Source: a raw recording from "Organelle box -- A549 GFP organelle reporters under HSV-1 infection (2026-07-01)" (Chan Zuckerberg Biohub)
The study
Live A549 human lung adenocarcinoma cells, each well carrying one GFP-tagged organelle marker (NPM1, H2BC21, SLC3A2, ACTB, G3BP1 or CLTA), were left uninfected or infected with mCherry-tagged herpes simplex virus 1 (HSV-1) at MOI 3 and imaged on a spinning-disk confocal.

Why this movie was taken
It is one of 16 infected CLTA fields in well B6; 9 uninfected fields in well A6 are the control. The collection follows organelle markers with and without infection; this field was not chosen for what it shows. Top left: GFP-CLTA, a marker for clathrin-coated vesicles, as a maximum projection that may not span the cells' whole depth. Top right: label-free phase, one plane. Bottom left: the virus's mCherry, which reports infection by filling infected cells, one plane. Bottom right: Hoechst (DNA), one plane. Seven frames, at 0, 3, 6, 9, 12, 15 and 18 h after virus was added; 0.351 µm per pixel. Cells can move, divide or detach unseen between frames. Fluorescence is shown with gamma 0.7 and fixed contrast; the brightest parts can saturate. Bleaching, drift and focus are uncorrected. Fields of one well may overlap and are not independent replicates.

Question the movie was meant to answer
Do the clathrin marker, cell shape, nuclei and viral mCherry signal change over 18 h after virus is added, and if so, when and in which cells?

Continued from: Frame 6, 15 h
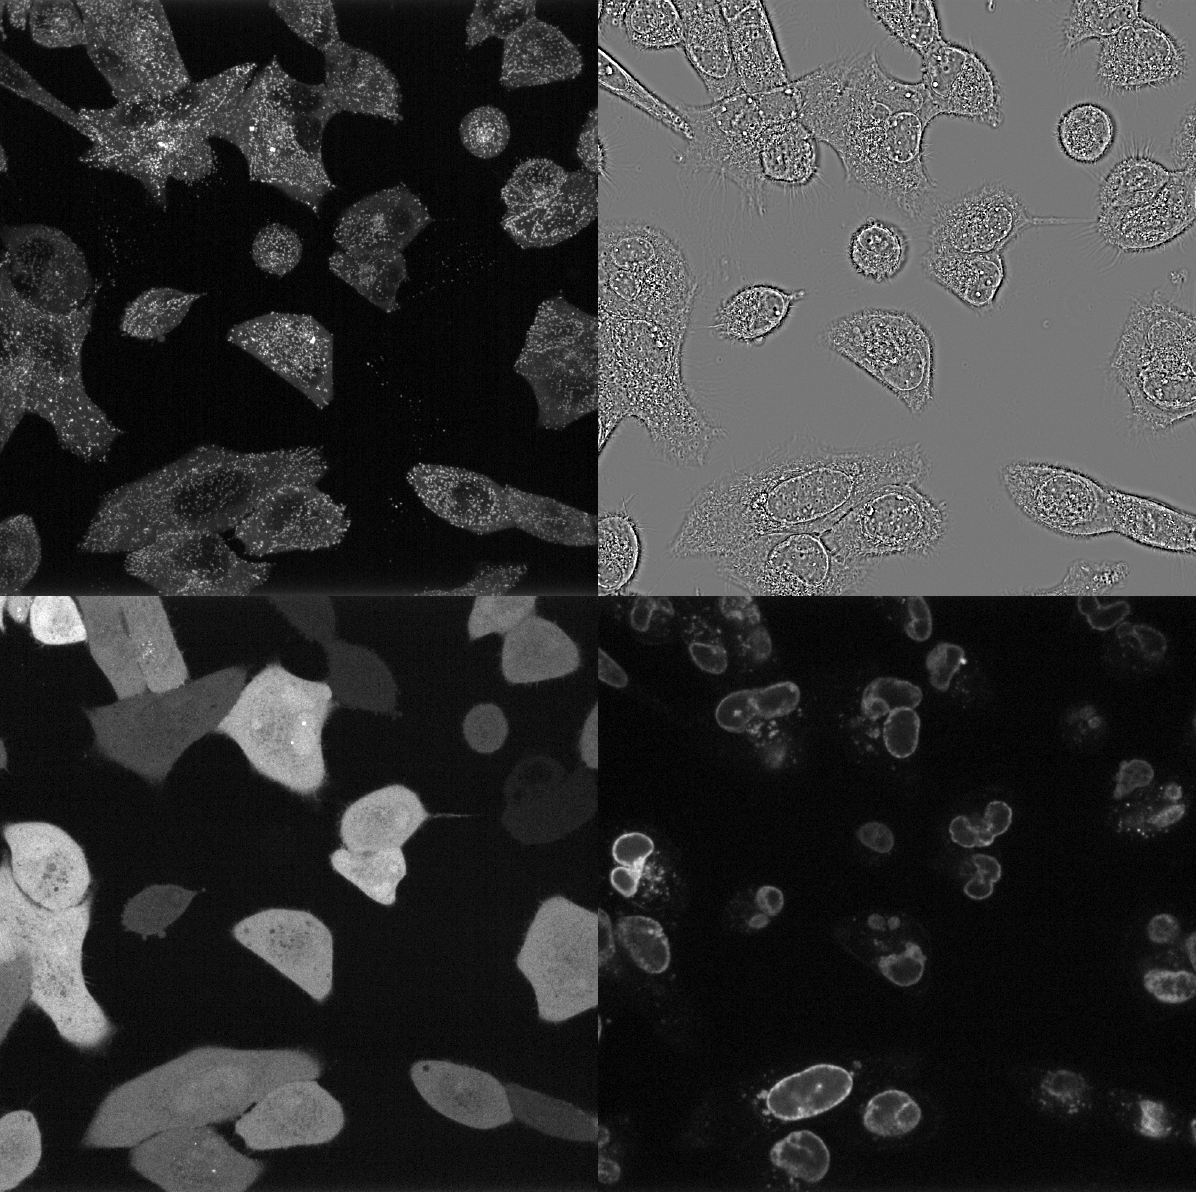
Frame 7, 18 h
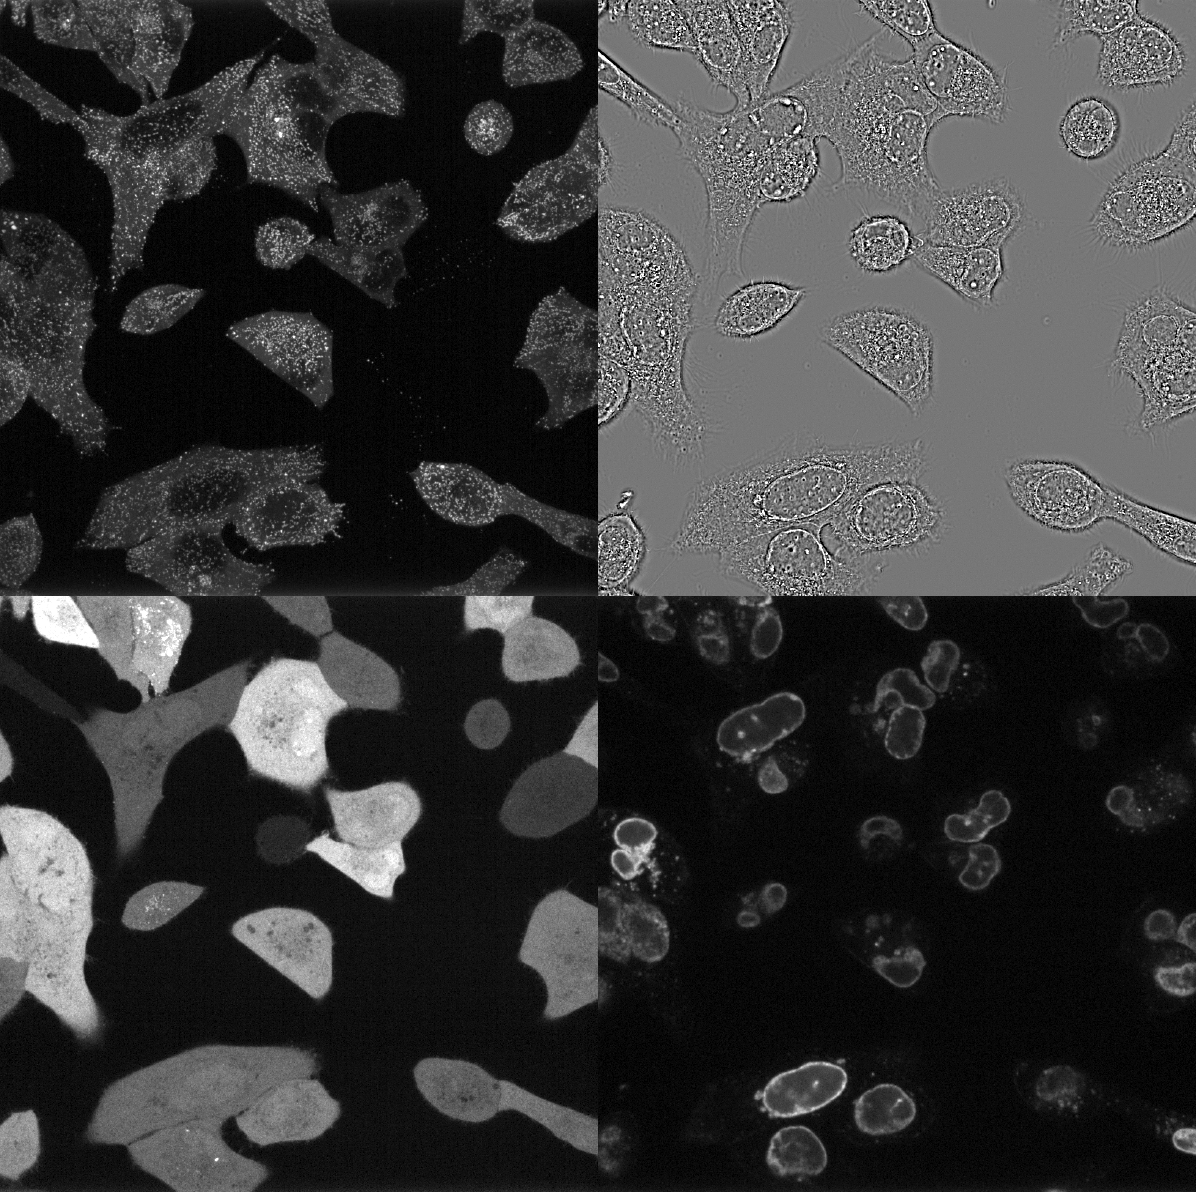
Viral expression is still reaching late starters, while several early-expressing cells are levelling off. The isolated round cell climbs about tenfold from the detection limit, and its nucleus becomes a bright crescent around a darker interior; the narrow cell at upper left turns faintly positive and the top-centre pair brightens about fourfold. The right-edge, left-edge, lower and long lower cells change by less than 10%, whereas the wedge-shaped cell still gains about 15%. The round cell now touches its infected neighbour, but its mCherry was already emerging before contact, so that contact did not start its infection. The compact cell pressed against the upper-left cell remains mCherry-negative, with an unrimmed nucleus.

mCherry granules multiply in one top-left cell and appear in the small pointed cell, perhaps lysosomal accumulation or viral protein assemblies. The upper central nucleus brightens in patches. The upper-left cell, far from collapsing, extends a tapered process almost 30 µm into open space as its nucleus becomes a large oval with a sharp DNA rim, fitting advancing viral replication in a still motile cell.

That cell's CLTA is now scattered and the wedge-shaped cell's bright focus has gone, but the upper central cell keeps its cluster: coarsening is brief and variable, with puncta persisting.

The boundary between the formerly blebbing cell and its neighbour is less distinct, but a partial cleft remains and the first cell stays clearly brighter. That favours close apposition or overlap over open fusion, without excluding it.

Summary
Clathrin coats bud vesicles from the plasma membrane, trans-Golgi and endosomes, while HSV-1 turns the nucleus over to viral DNA replication. At 0 h these A549 cells were mostly spread, with scattered CLTA puncta, frequent perinuclear clusters and no clear viral mCherry. By 3 h several had retracted or rounded before any mCherry was detectable. Faint mCherry filled a few of these cells at 6 h, spread to many more by 9 h, strengthened through 12 to 15 h, and was still appearing in late starters at 18 h as some early cells levelled off. Bright DNA rims around darker interiors, seen in one nucleus at 6 h, were common by 15 to 18 h, fitting replication compartments that push host chromatin outward. Several rounded cells respread, and one extended a long process, while making viral protein. CLTA puncta persisted, but perinuclear clusters became fewer and varied between cells, with brief coarsening in some. No infected cell visibly lysed.

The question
Largely answered. mCherry: none at 0 or 3 h, a few cells at 6 h (two barely above background), many at 9 h and nearly all by 18 h; one compact cell stayed negative. Three uninfected fields had none. Nuclei: rims with dark interiors appear from 6 h and accompany mCherry; uninfected nuclei keep ordinary texture, and some are in mitosis, which no infected cell in this field clearly shows after 0 h. Shape: cell cover falls from 64 to 40% by 12 h and ends at 42%; two other infected fields fall from about 81 to 46%, starting between 3 and 6 h. Uninfected fields spread from 50-59% to 90-97%. Clathrin: distinct perinuclear clusters fall from 24 to 3-7 by 9 to 18 h here, and similarly in the other infected fields, but are maintained or increase in uninfected ones. Mean CLTA brightness falls only 14%, no more than in the controls, so bleaching is not the cause, although rounding and projection hide some clusters. Loss of spreading and of clusters therefore goes with infection. Retraction at 3 h, before mCherry and absent from the other infected fields, remains unassigned; rounding in single cells is reversible and also occurs without mCherry. The control is one well.

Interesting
1. The upper paired cell's nucleus already had a DNA rim at 6 h, when its mCherry was barely detectable, while brighter cells had no obvious rim then, partly for lack of focus. Replication may begin near the reporter's detection limit and be loosely coupled to its brightness. In Vero cells, enlarged compartments and outward-moved chromatin appear after about 4 h (PMC6832731). Moderate confidence, from one cell. Test: label ICP8 or viral DNA at 4 to 8 h, with and without a viral polymerase inhibitor.

2. The central and lower cells were round at 6 h but pointed at 9 h, and the lower one had respread by 12 h. Contraction may be a passing phase of infection, since uninfected fields went on spreading. The reversal is clear; its mechanism is not. Test: frequent imaging with live actin and adhesion markers, comparing mock, UV-inactivated and replicating virus.

3. CLTA puncta on bare substrate beside the central cell, already there at 0 h, remain at 18 h, and similar trails follow withdrawing cells. They may be adhesive clathrin plaques or membrane torn off during retraction; clathrin plaques contain integrin αvβ5, whereas αvβ5-positive retraction fibres elsewhere carried hardly any of the clathrin adaptor AP2 (PMC10920918). Persistence is clear, identity is a guess, and the first trail predates viral expression. Test: TIRF with αvβ5, AP2 and membrane labels, then electron microscopy.

